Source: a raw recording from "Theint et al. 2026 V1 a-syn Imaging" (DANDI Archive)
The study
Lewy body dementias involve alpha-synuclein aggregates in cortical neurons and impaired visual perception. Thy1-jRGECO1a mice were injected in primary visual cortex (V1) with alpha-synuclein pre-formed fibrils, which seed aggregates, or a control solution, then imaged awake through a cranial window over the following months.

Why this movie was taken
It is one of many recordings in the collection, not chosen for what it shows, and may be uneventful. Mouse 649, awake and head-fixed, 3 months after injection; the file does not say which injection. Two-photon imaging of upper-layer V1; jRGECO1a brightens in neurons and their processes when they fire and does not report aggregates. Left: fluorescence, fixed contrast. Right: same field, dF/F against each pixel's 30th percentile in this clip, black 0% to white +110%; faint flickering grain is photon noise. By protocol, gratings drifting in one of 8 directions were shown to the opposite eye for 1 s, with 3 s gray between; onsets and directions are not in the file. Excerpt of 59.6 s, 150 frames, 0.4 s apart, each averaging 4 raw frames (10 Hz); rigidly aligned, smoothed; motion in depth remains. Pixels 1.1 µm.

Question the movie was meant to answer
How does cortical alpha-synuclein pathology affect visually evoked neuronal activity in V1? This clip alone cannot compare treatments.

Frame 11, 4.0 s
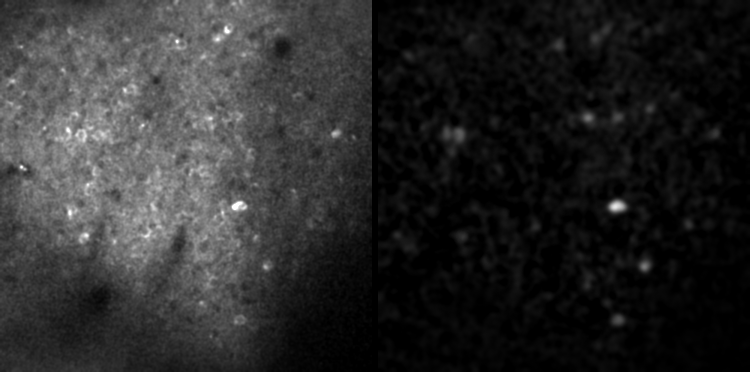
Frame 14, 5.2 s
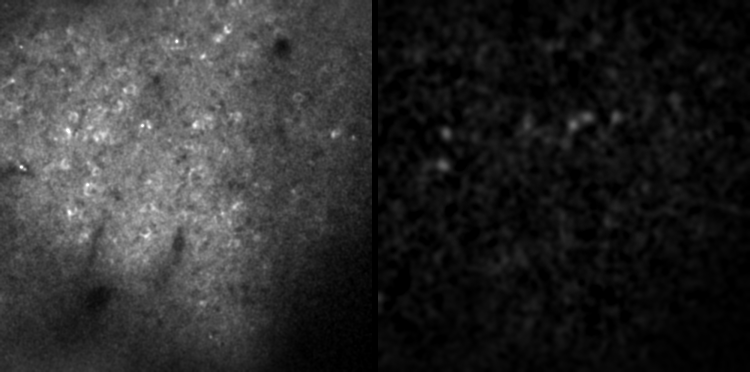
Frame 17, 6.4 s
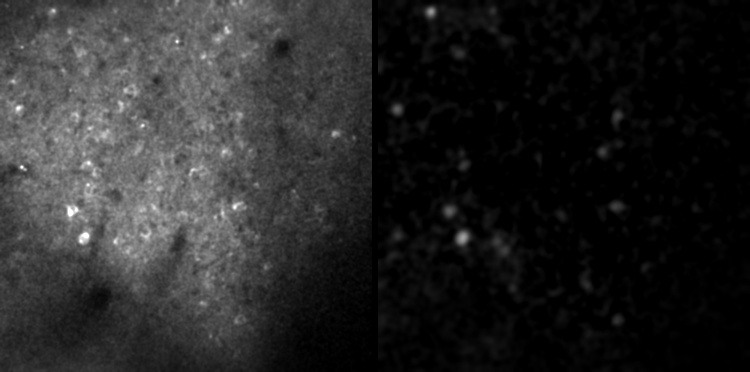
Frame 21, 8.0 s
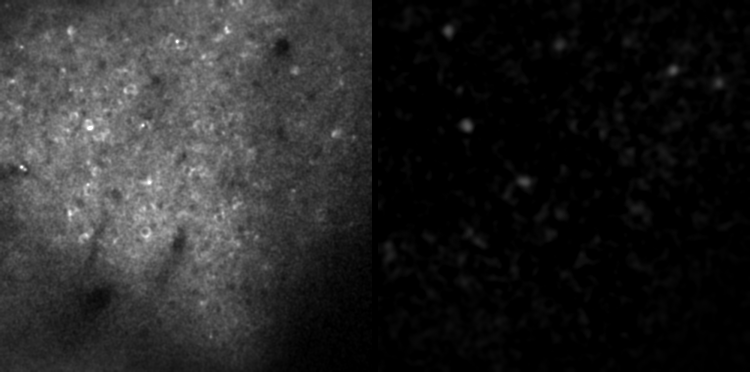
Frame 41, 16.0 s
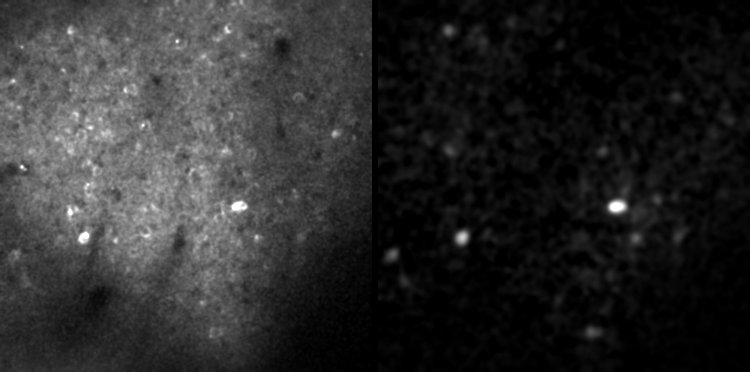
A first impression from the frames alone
An off-beat burst recruits the same multi-cell constellation early in the clip, and its minor members drop out later. The notes describe two distant cells re-firing after the shared neuropil rise. The sheets suggest a larger group. At 3.2 and 16.0 s the two strong cells fire together with the same faint somata, one above the left pair and one above the elongated profile, in matching places; these also appear at 18.4 s. The small soma beside the elongated profile is raised at 1.6, 3.2, 15.2 and 16.0 s. At 38.8, 42.4 and 54.4 s the core cells are active, but these minor partners are not evident. In the kymograph the elongated profile fires in doublets about 1.2 to 2 s apart (near 1.2/3.2, 14.4/16.0, 18.0/19.2 and 41.6/43.2 s). The second burst's lag from the neuropil peak varies, roughly 1.2 to 2.0 s, and neuropil is low. A simple offset response should be more tightly timed, so reactivation of a recurrently coupled ensemble with changing membership is an inferred alternative.

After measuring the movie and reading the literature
Two distant brain cells repeatedly fire together
In one minute of recording from an awake mouse shown moving stripes, two visual-cortex cells about 170 µm apart tended to fire together, and three fainter cells joined some extra bursts in the first 20 seconds, but the claimed five-cell group did not hold up once the bursts used to choose it were left out.

The tests that matter came out mostly against the finding. When the bursts used to pick the five cells are left out (three of 14 cycles), the correlation among them beyond the core pair is 0.07, no better than shuffled cycles or random cells. Recurrent coupling, stimulus direction and behaviour cannot be tested in these files.

What is seen. Two cells 172 µm apart fire together, with off-beat correlation 0.82, or 0.73 in held-out cycles. At 3.2 and 16.0 s the three minor cells named by the reader join, above noise and after local neuropil subtraction. Of these, only the cell above the elongated one keeps following the core in held-out cycles. A bottom cell, which the reader omitted, is active in five of six hand-picked off-beat events, more than any minor cell. Separately detected late bursts occur in both core cells in only two of 14 cycles. Neuropil was raised, not low, at 3.2 s.

Drop-out. One cell of three is silent above threshold after 20 s (nominal p 0.027, uncorrected). The other two decline but fire again. Core cells lean early by a similar test, and equal numbers of cells are early-only and late-only (four each). This is not evidence for an ensemble shedding members.

Timing. The 4-s stimulus clock is visible. I first read the second bursts as locked to grating offset, from hand-picked times. An objective detector changed this: the elongated cell's five late rises spread from 1.6 to 3.2 s after inferred onset. The reader was right that the delay varies. The bottom cell, by contrast, is locked: 11 of 16 rises near expected offset (p 0.002). Variable delay does not by itself imply recurrent reactivation; state or eye movement gives it too.

Explanation (inferred). Ordinary co-activity of cells sharing input, with slow gain changes, is most likely (about 50%); arousal or eye-movement events are next (30%). Partial correlations after removing the population mean (0.43) and some event overlap favour more specific grouping, but include the selected events. Large motion is excluded; small depth changes are not (image match correlates -0.48 with activity). Averaging and the short excerpt limit burst timing and the early/late comparison.

Other movies. The same field was not found in any of five. Distant correlated pairs occur in all five, so that feature is generic.

Literature. The source paper was unavailable. The nearest result I opened is delayed reactivation after brief grating flashes in awake V1 (PMC4537103). What remains new is small: late firing of a few cells after a 1-s grating, cause untested.

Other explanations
1. Arousal, running or eye-movement events (about 30%). For: early off-beat events recruit 14-22 of 90 ROIs, above usual; each named cell correlates with the population mean (0.33-0.53); variable timing. Against: partial correlations remain after regressing that mean (0.43 excluding core pair, p<0.001), though this includes the selection events. No behaviour in the files, so untested.
2. Recurrent ensemble re-activated internally with changing members (about 12%). For: variable delay; core-pair persistence; partial correlations; overlap of the six events (Jaccard, no core cells) 0.09-0.42, versus core-silent frames mean 0.09, 95th percentile 0.25. Against: only 2 of 15 event pairs exceed that percentile (0.33 and 0.42); held-out five-cell correlation vanishes; membership change is nominal in 1 of 3 cells. No test here identifies synaptic coupling.
3. Fixed-delay OFF response of the core pair (about 3%): timing against it, above; it remains plausible for the bottom cell.
4. Motion, focus, neuropil or bleaching (about 5%). Against: residual shift at most 0.35 px, local subtraction, minor baselines change by 4.6-6.5% between first and last third. For: image match falls with elongated-cell activity (r -0.48), core baselines fall 11-12%, and a filament brightens at frames 9 and 98, unresolved.

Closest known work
PMC4537103 (passages read), nearest: brief grating flashes in awake mouse V1 evoke early and late responses; tuning of the two is correlated, and the authors infer preferential reactivation of the same population. Same: evoked then later firing in the same cells. Differs: 17-50 ms flashes, no evident late LFP activity beyond 200 ms flashes; here 1-s gratings. Left as new: only late firing of a few cells after a 1-s grating, with cause untested.
PMC8376248 (passages read): V1 ensembles with persistent core and changing members, and neurons tuned to inter-stimulus periods or locomotion; scale is days to weeks.
PMC11015011 (abstract only): stimulus-inactivated neurons in V1 ensembles.
PMC8643497 (passages read): synuclein-fibril mice, S1, raised correlations during whisking; not comparable, as this mouse's injection is unknown.

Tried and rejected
Closed five-cell group: rejected. Fixed 2.0-s offset timing for the core: first suggested by hand-picked bursts, rejected after objective detection. Full-clip shuffle p values (0 of 2000) discounted because cells were selected on those events. Motion as main cause: rejected (the estimator recovered an imposed shift). Same-field test: run, no match. Checks failed and were rerun. Not possible: raw 10 Hz traces, true stimulus timing and direction, behaviour.
Processing: four-frame averaging limits timing to 0.4 s and can merge or split bursts; the 60-s excerpt (600 of 1500 raw frames) makes early/late comparison fragile; the right panel's contrast clips bright cells and hides faint ones; smoothing and a single plane cannot exclude small depth shifts. None readily creates simultaneous spots 172 µm apart.

